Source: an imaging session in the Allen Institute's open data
# Somatostatin cells with activity in reserve: quiet on grey, modest for learned pictures, roused by a film

For an hour, a mouse watched eight pictures that it had known for 40 sessions. The somatostatin interneurons in a patch of its primary visual cortex answered these pictures promptly but modestly, and two of them looked almost dormant. Then a short film began, and the same cells produced calcium signals eight to ten times larger on average. A typical flash of the pictures on which the animal had been trained had used only a small part of their range.

The hour of pictures held a second surprise. Although these cells are thought to pool activity over a wide area of cortex, their responses depended on where the eye was pointing. In one of the clearest cases, a small shift of gaze changed a cell's answer to one picture ninefold and left its answer to another untouched.

## The circuit and the experiment

Other work has established the outline of the circuit. Somatostatin (Sst) cells are inhibitory neurons, many of which act on the dendrites of pyramidal cells. In the upper layers of visual cortex they are recruited by pyramidal axons running horizontally across the map of visual space (Hakim et al., 2018). The excitatory synapses they receive facilitate, growing stronger during a train of spikes, so the inhibition they return builds with a delay (Stachniak et al., 2023, in whisker cortex). They inhibit, and are inhibited by, a second class of interneurons, the VIP cells (Millman et al., 2020).

This Allen Institute session imaged one plane, 275 µm deep and probably in lower layer 2/3, in a 195-day-old male mouse whose Sst cells made the calcium indicator GCaMP6f. The mouse had learned to lick when a repeating picture changed. This was its first passive session with these pictures: the spout was withdrawn and no reward came. Pictures appeared for 250 ms every 750 ms, with 352 changes and 201 omitted flashes. Five minutes of grey screen came before and after, and ten showings of a 30-second natural film came last. The mouse mostly sat still, walking slowly during 5% of the flashes.

Fifteen fluorescent profiles were followed. Seven have the shape of cell bodies, three bright and four dim, and are called cells A to G here. The other eight look like dendrites or out-of-focus cells and may partly duplicate the seven, so they serve only as supporting evidence. Activity is given as the percentage rise in fluorescence above rest, which is probably understated in the dim cells, D to G. All measurements come from this one mouse on this one day.

## The film evokes signals eight to ten times larger

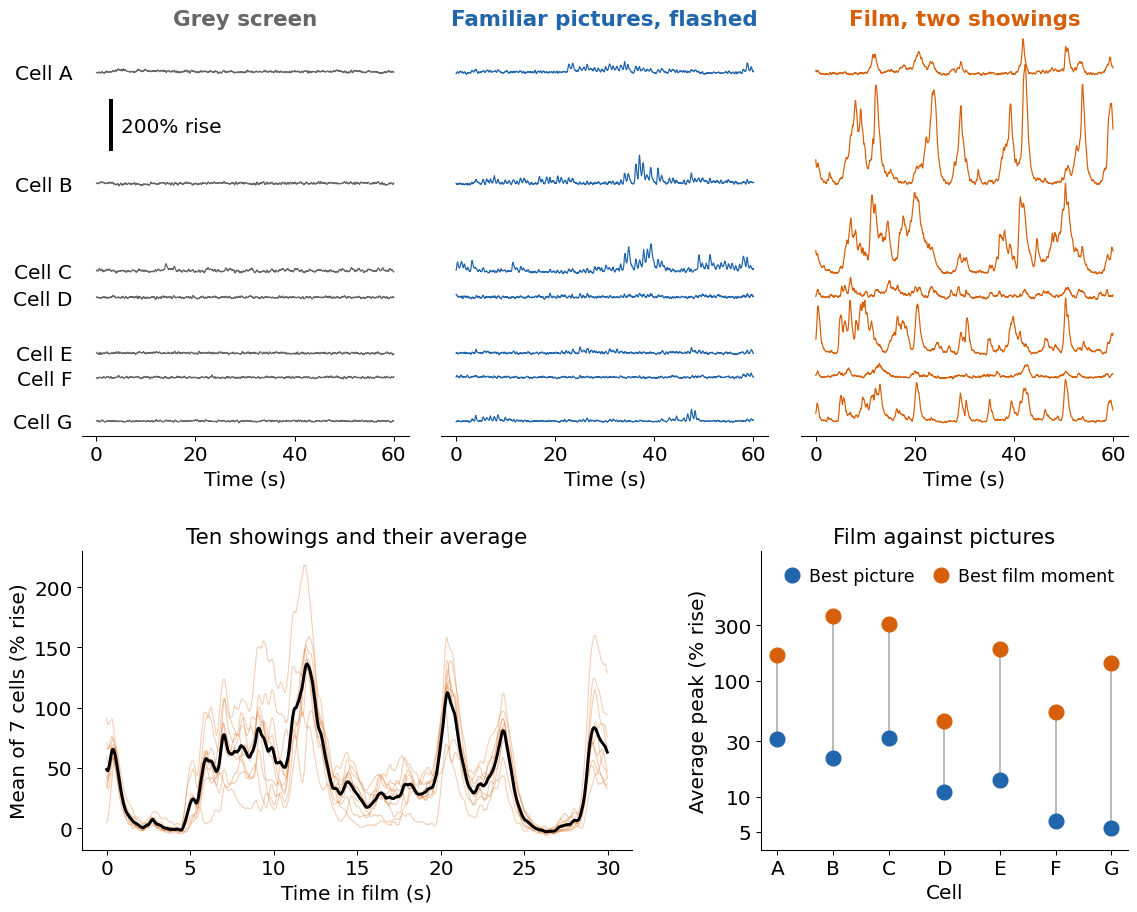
The upper traces show one minute of each condition on the same scale, with the mouse still throughout. Averaged over presentations, each cell's best picture raised its fluorescence by 5–32% at the peak. Its best moment in the film raised it by 45–359%. The ratio ran from 4 to 26 across the seven cells, with a median of 9.6, or 8 if the brief picture peaks are left unsmoothed. The eight other profiles also all favoured the film, by 3 to 9 times. Nor was this one lucky moment: the median cell spent about 60% of the film above the peak reached by its best picture. Cell G, nearly flat during most of the pictures, peaked at 141%.

Pictures could drive the cells hard, but seldom did. Each cell's largest response to a single flash reached 40–90% of its largest signal in the film. Most flashes were also repeats, to which the cells had adapted; against a picture's first flash, the film's advantage was about sixfold.

The film responses repeated well. A cell's time course correlated at 0.74 between showings in the median, against at most 0.11 when showings were shifted in time. The cells shared much of their pattern, with a median correlation of 0.48 between their average time courses. They surged together near 12 and 20 seconds, and fell back to rest together at about 2–4.5 and 25.5–28 seconds. Having something on the screen was therefore not enough; particular passages drove them.

The mouse was more aroused during the film, but this does not explain the gap. The ratio was still 10 in the first three showings, when it hardly moved, and a gap of similar size remained at matched pupil size. Fully subtracting the glow of the surrounding tissue, the neuropil, widened it. The focus appears to have drifted, and the picture responses of cells E and G doubled over the hour, but the gap was still sevenfold against the last quarter-hour of pictures. Calcium also accumulates during a long stimulus, but with the decay time measured here, 0.26 seconds, simple accumulation would give only about a twofold advantage. The indicator does exaggerate bursts, so the difference in spikes may well be smaller than the difference in fluorescence.

One plausible mechanism is synaptic facilitation. A moving scene can keep pyramidal cells firing for seconds, while a quarter-second flash may end before their synapses onto Sst cells reach full strength. This is a guess, because the film differed from the pictures in motion, duration, content and familiarity all at once. Familiarity alone would be an awkward explanation, since Sst cells in layer 4 become more active as a grating grows familiar (Hayden et al., 2021).

## On a blank screen only one cell is detectably active

Across ten minutes of grey screen, six of the seven cells produced no detectable calcium event. Cell C produced 40, and the eight other profiles two between them. The median cell went from no events on grey to 2.7 per minute during pictures and 53 per minute during the film. Events also grew, their median size doubling from pictures to film. Isolated spikes probably escape detection, so silence here means an absence of bursts.

Cell C's spontaneous events were about nine-tenths the size of those it made during pictures, but they were solitary. During its larger spontaneous transients it brightened by 28%, while each of the other six cells changed by about 1% or less. During pictures, by contrast, flash-to-flash fluctuations were shared among cells, with a mean correlation of 0.20.

Omitted flashes were equally quiet. The 201 omissions yielded four events in all fifteen profiles, every one in cell C, and fluorescence simply continued to decay from the previous flash. In this task VIP cells are known to ramp up between familiar pictures and through omissions (Garrett et al., 2020), so they may help to hold Sst cells down. Lack of excitation would look the same, because calcium imaging can hardly reveal inhibition of a cell that is already silent.

## Nearly every picture excites

Picture responses began about 70 ms after onset, reached half height at 110 ms and peaked near 255 ms. Of the 56 pairings of a cell with a picture, 52 gave significant excitation, and 43 still did after the neuropil was fully subtracted. None gave suppression, though it would be hard to see in such quiet cells. Tuning was broad: median sparseness was 0.27, on a scale where 0 means equal responses to all pictures and 1 means a response to only one.

Large responses were nonetheless rare. A given cell produced a distinct event on only 1–15% of flashes, and 71% of flashes produced none in any of the seven. The cells also had their own preferences. From a single flash, the seven together identified the picture in 46% of held-out trials, where chance is 12.5%. All fifteen profiles reached 65%, but their average signal alone reached only 17%.

This pattern would arise if each cell sums many pyramidal inputs, enough to respond to almost anything, while drawing on a different sample from its neighbours. Different pictures would then call up different sources of inhibition.

## A small shift of gaze changes the response, picture by picture

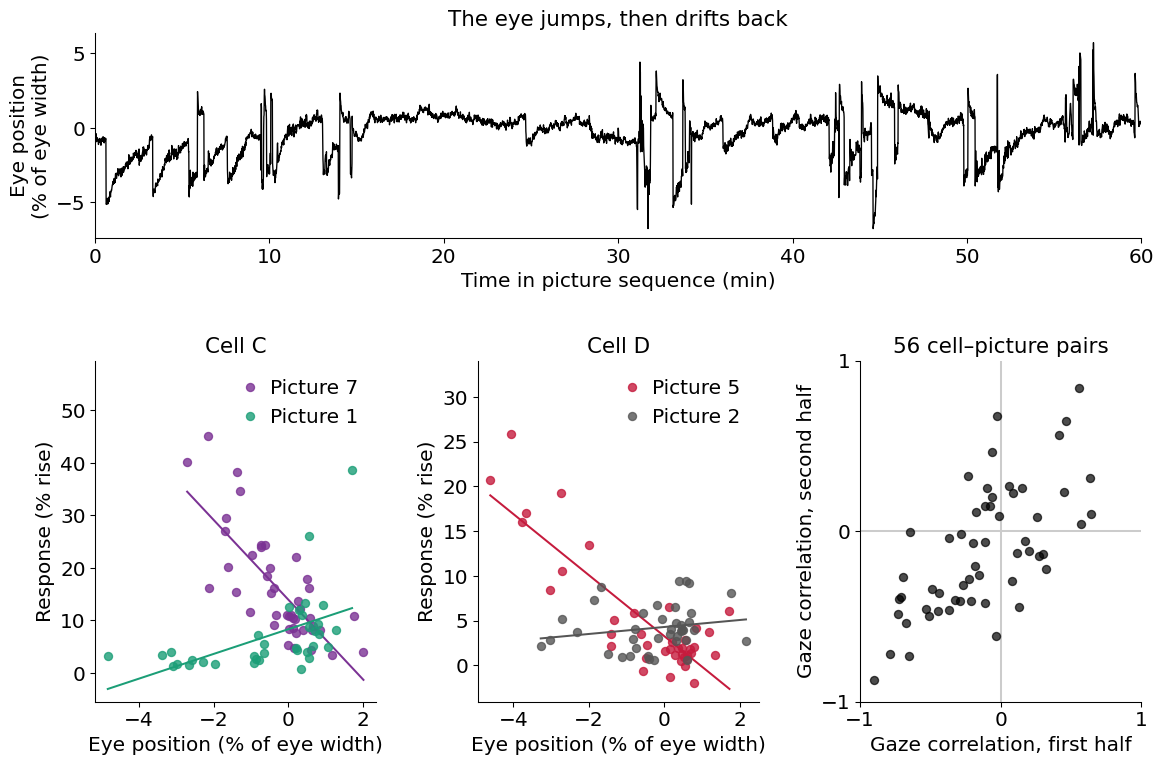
During the hour of pictures the eye made 64 detectable horizontal jumps, typically about 4% of the eye's width. After a jump it often stayed displaced for tens of seconds while drifting back. The same picture therefore landed on slightly different parts of the retina at different times.

The cells registered the difference. In the lower left and middle panels, each dot is one run of repeats of a picture, with the mouse still and its pupil undilated. Cell D responded to picture 5 with an 18% rise when the eye was displaced to one side, and with 2% when it was near or beyond its usual position. Its response to picture 2 stayed at about 4%. In cell C, the same displacement raised the response to picture 7 from 11% to 39% and lowered the response to picture 1 from 10% to 2%.

These are among the clearest cases, but the effect was widespread. Eye position mattered in 15 of the 56 cell–picture pairs, including at least one in every cell, after allowing for pupil size, elapsed time and brain movement. Shifting the eye record in time gave about one such pair on average and never more than eight. The pattern of effects in the first half-hour recurred in the second, with a correlation of 0.67 (lower right). It survived full neuropil subtraction and the exclusion of the ten seconds after each jump.

On held-out stretches of the session, picture identity explained an average of 15% of a cell's single-flash variance. Knowing horizontal eye position added 3–4 percentage points, mostly in cells C and D, and about 5 when the mouse was calm. Over the whole hour, that was less than pupil size added (5.5), and somewhat more than walking (2.1) or the number of preceding repeats (1.9).

The probable mechanism is retinal: moving the eye slides edges and textures into or out of the region that feeds the cell. A general change in excitability could not raise one response and lower another in the same cell, as happened in cells A and C. Some general effect may coexist, since 11 of the 15 significant effects favoured the same direction of gaze. If the retinal reading is right, wide pooling has not erased these cells' sensitivity to position, and part of what looks like noise in their responses is vision.

## A changed picture adds a late response

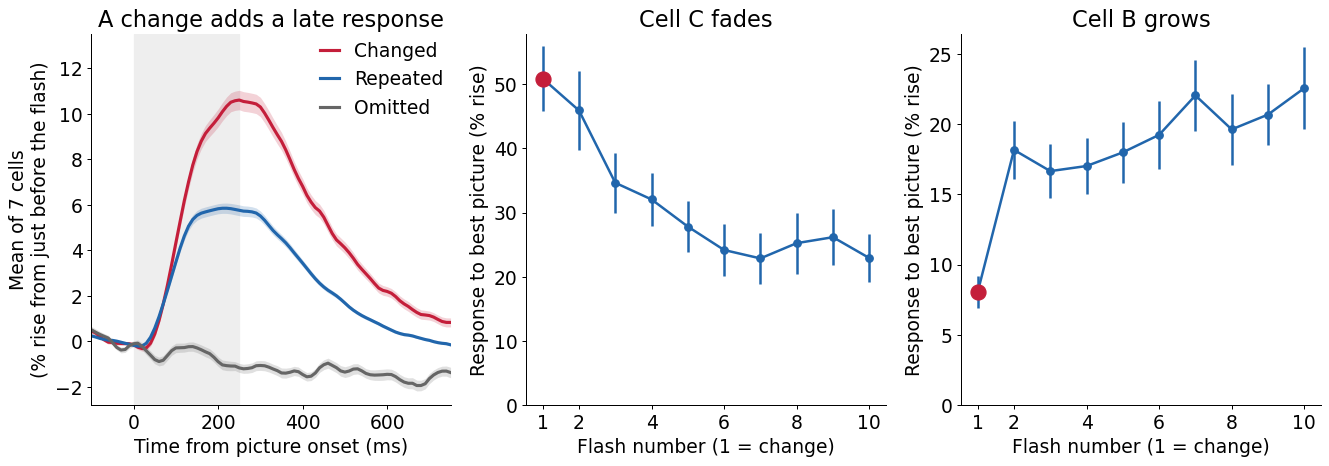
With nothing to be gained from noticing it, a change of picture still evoked 1.7 times the response that the same picture evoked from its sixth flash onward (95% interval 1.6–1.8). Six of the seven cells showed this, in a stationary mouse, and the ratio eased from 1.9 in the first half-hour to 1.5 in the second. At moments when a change could have come but the picture stayed the same, the ratio across all profiles was 1.0.

The extra response came late. At 70–110 ms, changed and repeated pictures gave nearly the same signal, with a ratio of 1.1 (interval 0.9–1.3). By 200–300 ms the ratio was 1.8, although the indicator's exaggeration of bursts may contribute to this widening. The response to a repeat levelled off at about 150 ms, whereas the response to a change kept climbing until the picture vanished. With further flashes the average rise from the pre-flash level slid from 7.9% to 6.2% on the second, and settled near 4.6% by the seventh.

A missed flash did little to restore it. After allowing for calcium left over from preceding flashes, the response following an omission was 1.02 times the usual one (interval 0.89–1.17). Only cell C showed some recovery. The adaptation is thus specific to the picture and outlasts 1.25 seconds of blank screen.

One plausible account is that repetition spares the first volley of input but shortens the pyramidal firing that follows, which facilitating synapses would be especially good at reporting. No expectation signal is needed for this. Whatever its source, any extra inhibition would fall on the later part of the cortical response to a change.

## Two cells adapt in opposite directions

The average hides a disagreement, shown in the middle and right panels above, where calcium left over from the preceding flash has been allowed for. Cell C answered its best picture with a 51% rise on first appearance and 25% on late repeats, and it declined in 37 of 46 runs of that picture. Cell B did the reverse. Its best picture evoked 8% on first appearance and 22% on late repeats, and it grew in 39 of 44 runs. Cell B made most of its shift by the second flash, whereas cell C faded over about five repeats.

Cell B's growth appeared in both halves of the session. It was, however, largely confined to that one picture; across all eight, the cell treated changes and repeats about equally. It was also the exception: of the 56 cell–picture pairs, 27 declined significantly and only this one grew.

Both forms of adaptation are known in Sst cells. During sustained high-contrast stimulation, Heintz et al. (2022) found that 68% depressed and 32% sensitized. Here the two forms appear with learned pictures and carry across half-second gaps. Because cell B's growth depended on the picture, a reasonable guess is that it belongs to a particular set of inputs, and does not mark a fixed subtype of cell. Either way, repetition need not weaken every source of inhibition alike.

## Arousal amplifies the response to pictures

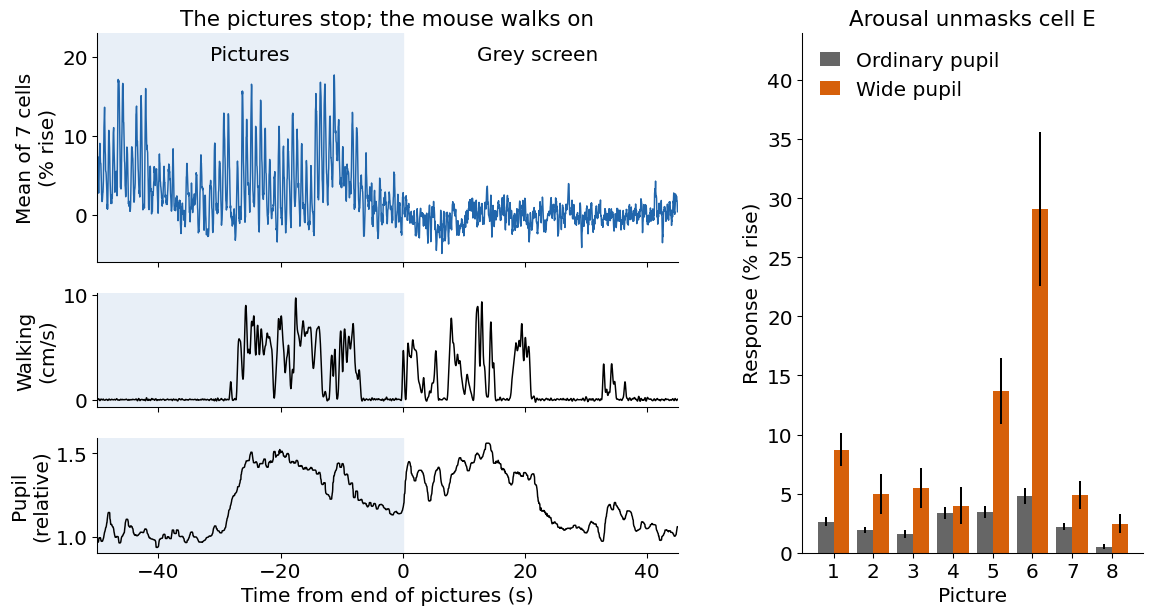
During the ten episodes of walking, picture responses were 1.65 times their size at rest (interval 1.3–1.9). Six cells gained, by 1.3 to 3.3 times. The exception was cell C, the only spontaneously active one. Leg movement was not required. When the mouse sat still with its pupil more than 20% wider than usual, responses were 1.7 times those in calm periods.

In cell E, arousal revealed a response that was otherwise barely visible. Picture 6 evoked a 5% rise with an ordinary pupil and 29% with a wide one, in about ten runs that mostly fell in or near bouts of walking. The other pictures averaged about 2% and 7%. Wide-pupil periods covered a tenth of the flashes but held 48 of this cell's 69 large responses, those above 25%.

Without a picture, arousal produced no detectable bursts. The left panels show the mouse walking on, pupil wide, after the last flash, while the cells stay quiet. No event occurred in any profile during the 21 seconds of walking on grey. Dipoppa et al. (2018) found that locomotion raises most Sst cells' activity on a grey screen, and so short a sample cannot exclude a modest rise, especially as movement itself probably shifted the brightest cells' fluorescence by about 5%. The gain during pictures agrees with their results for large stimuli. The gain was smaller in the film: at matched moments, walking multiplied activity by only 1.1, or 1.3 after allowing for a decline across showings. By then, however, the pupil was wide even at rest.

Acetylcholine is a candidate mechanism, since it depolarizes Sst cells of the Martinotti type and lets pyramidal cells recruit more of them (Obermayer et al., 2018). A modest depolarization would do nothing visible to a cell far below threshold, a great deal to one near it, and proportionally little to one already driven hard. That ordering matches grey, pictures and film. It remains a guess, because stronger pyramidal input, or more light through a wider pupil, could also contribute.

## What the session suggests

In this mouse, strong Sst activity had to be called up by visual input. Brief familiar pictures usually left the cells near the bottom of their range, where a change of picture, a shift of gaze or a rise in arousal could each multiply the response. The film carried them, showing after showing, to levels that only rare flashes approached. Seven cells cannot establish how common this is, and neither their inputs nor their targets were recorded. But they show that an Sst cell which looks weak or unreliable with flashed pictures can be among the most dependable responders to a moving scene.

